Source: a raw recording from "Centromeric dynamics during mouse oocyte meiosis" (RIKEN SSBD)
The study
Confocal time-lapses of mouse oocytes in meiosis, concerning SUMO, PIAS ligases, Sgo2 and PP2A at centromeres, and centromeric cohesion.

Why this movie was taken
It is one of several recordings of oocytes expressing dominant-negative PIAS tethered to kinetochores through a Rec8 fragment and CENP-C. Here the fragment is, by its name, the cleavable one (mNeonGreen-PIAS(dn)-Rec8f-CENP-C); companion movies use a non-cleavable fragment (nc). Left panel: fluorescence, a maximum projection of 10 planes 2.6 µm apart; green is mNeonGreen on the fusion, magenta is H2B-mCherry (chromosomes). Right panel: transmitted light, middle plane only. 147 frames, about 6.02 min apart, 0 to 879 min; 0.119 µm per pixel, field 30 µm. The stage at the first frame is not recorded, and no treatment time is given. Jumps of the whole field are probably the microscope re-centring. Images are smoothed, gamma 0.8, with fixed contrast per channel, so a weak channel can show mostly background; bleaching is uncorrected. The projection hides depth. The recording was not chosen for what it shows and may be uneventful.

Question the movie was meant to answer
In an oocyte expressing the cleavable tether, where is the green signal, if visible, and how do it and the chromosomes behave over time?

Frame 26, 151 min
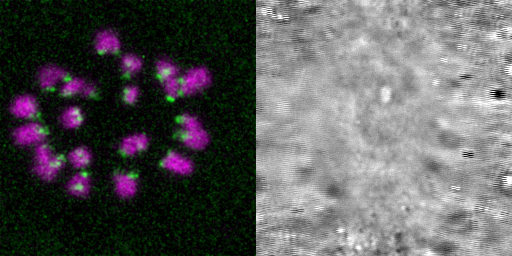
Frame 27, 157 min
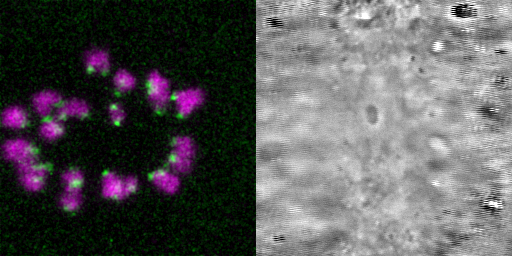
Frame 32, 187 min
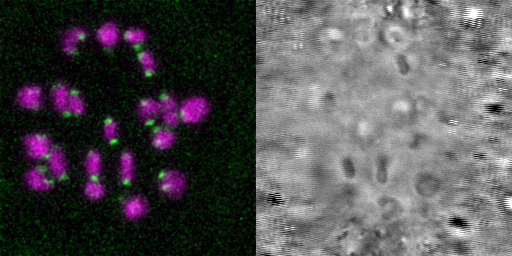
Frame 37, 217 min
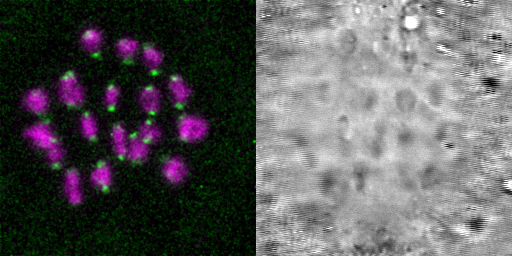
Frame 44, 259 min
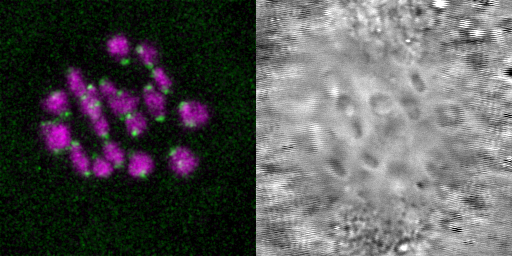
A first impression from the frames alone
The two homologous centromeres of many bivalents carry unequal fusion signal, and the brighter one is usually on the same side of the group. Seen: from about 187 to 223 min, and less consistently to 259 min, several bivalents have a strong mNeonGreen focus at their lower end and a weaker or missing one at the upper end. These include the small central bivalent and the 4 µm rod. The earlier notes record foci at opposite ends but not this shared polarity. Inference: a spindle tilted in depth would put one set of centromeres closer to a sampled plane or the objective, and with planes 2.6 µm apart this is the leading explanation. Less likely, homologous centromeres could bind different amounts of CENP-C fusion, but independent bivalents should then show random polarity. If the polarity survives depth correction, the two spindle sides would differ in fusion loading or turnover. I judged this by eye on contact sheets.

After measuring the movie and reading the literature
Uneven centromere spots, probably coarse depth sampling
In single frames the two centromere ends of paired chromosomes often look unequally bright, but the brighter end is not reliably on one side of the group and often swaps, which coarse sampling of depth by the microscope could produce.

The test that would settle the cause, each focus's depth in the original stack, cannot be run on these projections. What follows on mechanism is inference.

In prometaphase I each bivalent carries a centromere at either end, marked here by the CENP-C fusion. The first reader saw the lower one brighter in many slim bivalents. Unequal ends are plainly visible in frames 30-45. Across 65 bivalent-frames in frames 32-44, peaks differ by a median of about 1.4-fold, and 45% by more than 1.5-fold, beyond image noise and without appreciable clipping.

The shared direction is not sustained. The bottom is brighter in 37 of 59 near-vertical bivalent-frames (p=0.067, counting repeats as independent; some cuts reach 0.043), so a weak lean is not excluded. Frames 32-33 are 7 of 7, probably what caught the eye, but frames 31 and 35 are 2 of 6. The mean ratio is 1.08 (CI 0.94-1.24), and bivalents in a frame agree no more than coins (p=0.45). A planted 1.3-fold common bias would be found in 89% of trials. None of four companion movies shows a common side; one is poorly segmented.

The brighter end also changes. In seven hand-linked bivalents it switched in 26 of 49 steps, though many involve near-equal ends. Requiring more than 1.5-fold in both frames leaves 3 of 8. Still, five of seven bivalents are strongly unequal in both directions at some time; the rod is so only at the bottom. A small fixed homologue difference therefore remains possible: bivalent identity explains 20% of variance (p=0.08).

Foci drifting between planes 2.6 um apart could produce this. With an assumed 2 um axial blur, simulated equal foci match the observed inequality, but other widths would not. Dim foci are slightly more spread than bright foci dimmed with added noise (0.39 against 0.34), modest support for defocus. Two results do not help this reading: the greener end has less H2B in this movie (rho -0.62), barely so in others, and the two ends' changes tend to go together (rho 0.28, p=0.06).

The source paper was not found, and the record is silent. The nearest opened result is stable, strain-based centromere asymmetry in hybrid mouse oocytes (PMC6063951). Nothing new is established here. I score the finding as a probable sampling and projection effect of low interest, as the first reader suspected, without needing a sustained spindle tilt.

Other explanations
1. Spindle tilt giving a common near side (the first reader's preferred cause). As a transient contribution (frames 32-33, perhaps 43-44) about 25%; sustained, below 10%. For: 7/7 and 6/6. Against: 2/6 in frames 31 and 35. Inference: common tilt gives a common sign only if bivalents also share depth. Green/H2B anticorrelation does not favour it. Untested directly: needs the z-stack.
2. Fixed difference between homologues in CENP-C fusion binding. As main cause about 10%. For: identity takes 20% of variance, p=0.08; strong readings flip in only 3 of 8 steps; two of seven bivalents never exceed 1.5-fold on the other side. Against: five of seven do. Simulated power for a fixed 1.5-fold difference in all seven was 0.96, for 1.3-fold only 0.63. Needs a reference centromere marker.
3. True spindle-side difference in loading or turnover, 2-3%. For: weak bottom lean (37/59; 15 to 10 strong readings). Against: geometric mean 1.08 (CI 0.94-1.24), no agreement within frames, 0 of 4 companions.
4. Camera noise or saturation alone, below 5%: noise gives 0.21 of 0.80 log2 sd.
5. Merged or neighbouring bivalents lending a focus to an end: 10-15% as a major part; smaller objects gave a similar result.
Percentages overlap because causes can add.

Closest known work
PMC6063951 (opened at passages) is the nearest: mouse F1 hybrid (C57Bl/6 x SJL) oocytes. Same: unequal signal on the two homologous centromeres of meiosis I bivalents, live, with H2B-mCherry; spindle-half asymmetry in tubulin (cortical/central 1.274). Different: satellite and Spc24 labels, asymmetry noticeable in two identifiable bivalents and attributed to parental strain, not a CENP-C fusion whose brighter end often changes. It also reports a low level of asymmetry (ratio 0.80) in the other bivalents. Left as new here: nothing established; only that this fusion's apparent asymmetry is unstable in projection. PMC13679647 (not opened; abstract): CENP-A and CENP-C fall with age in mouse oocytes; homologue polarity not described in the abstract. PMC10721191 (not opened; abstract): CENP-C dynamics in Drosophila oocyte prophase. PMC8013787 (searched inside): centromeric cohesin deprotection; no match in the passages returned.

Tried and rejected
Whole-end sum in place of peak (36/59 bottom, mean log2 0.02); slimmer or smaller objects (p 0.043 to 0.21, uncorrected); each frame's common axis in place of vertical (44/75, p=0.17); companions. L18 is unreliable because its bivalents overlap (median |log2| 1.98). After frame 44 there are few isolated bivalents and green fades: 12/27 bottom in frames 45-61, with larger asymmetry (median |log2| 0.94, 85% above 1.5-fold), not interpreted. Frames 28-31: 6/14 bottom. I could not relate sides to cortex or egg pole. Tracks were hand-linked and could contain swaps, which would inflate flips. Not run because data are lacking: depth correction in z-stacks, a reference centromere marker, and measured axial blur.

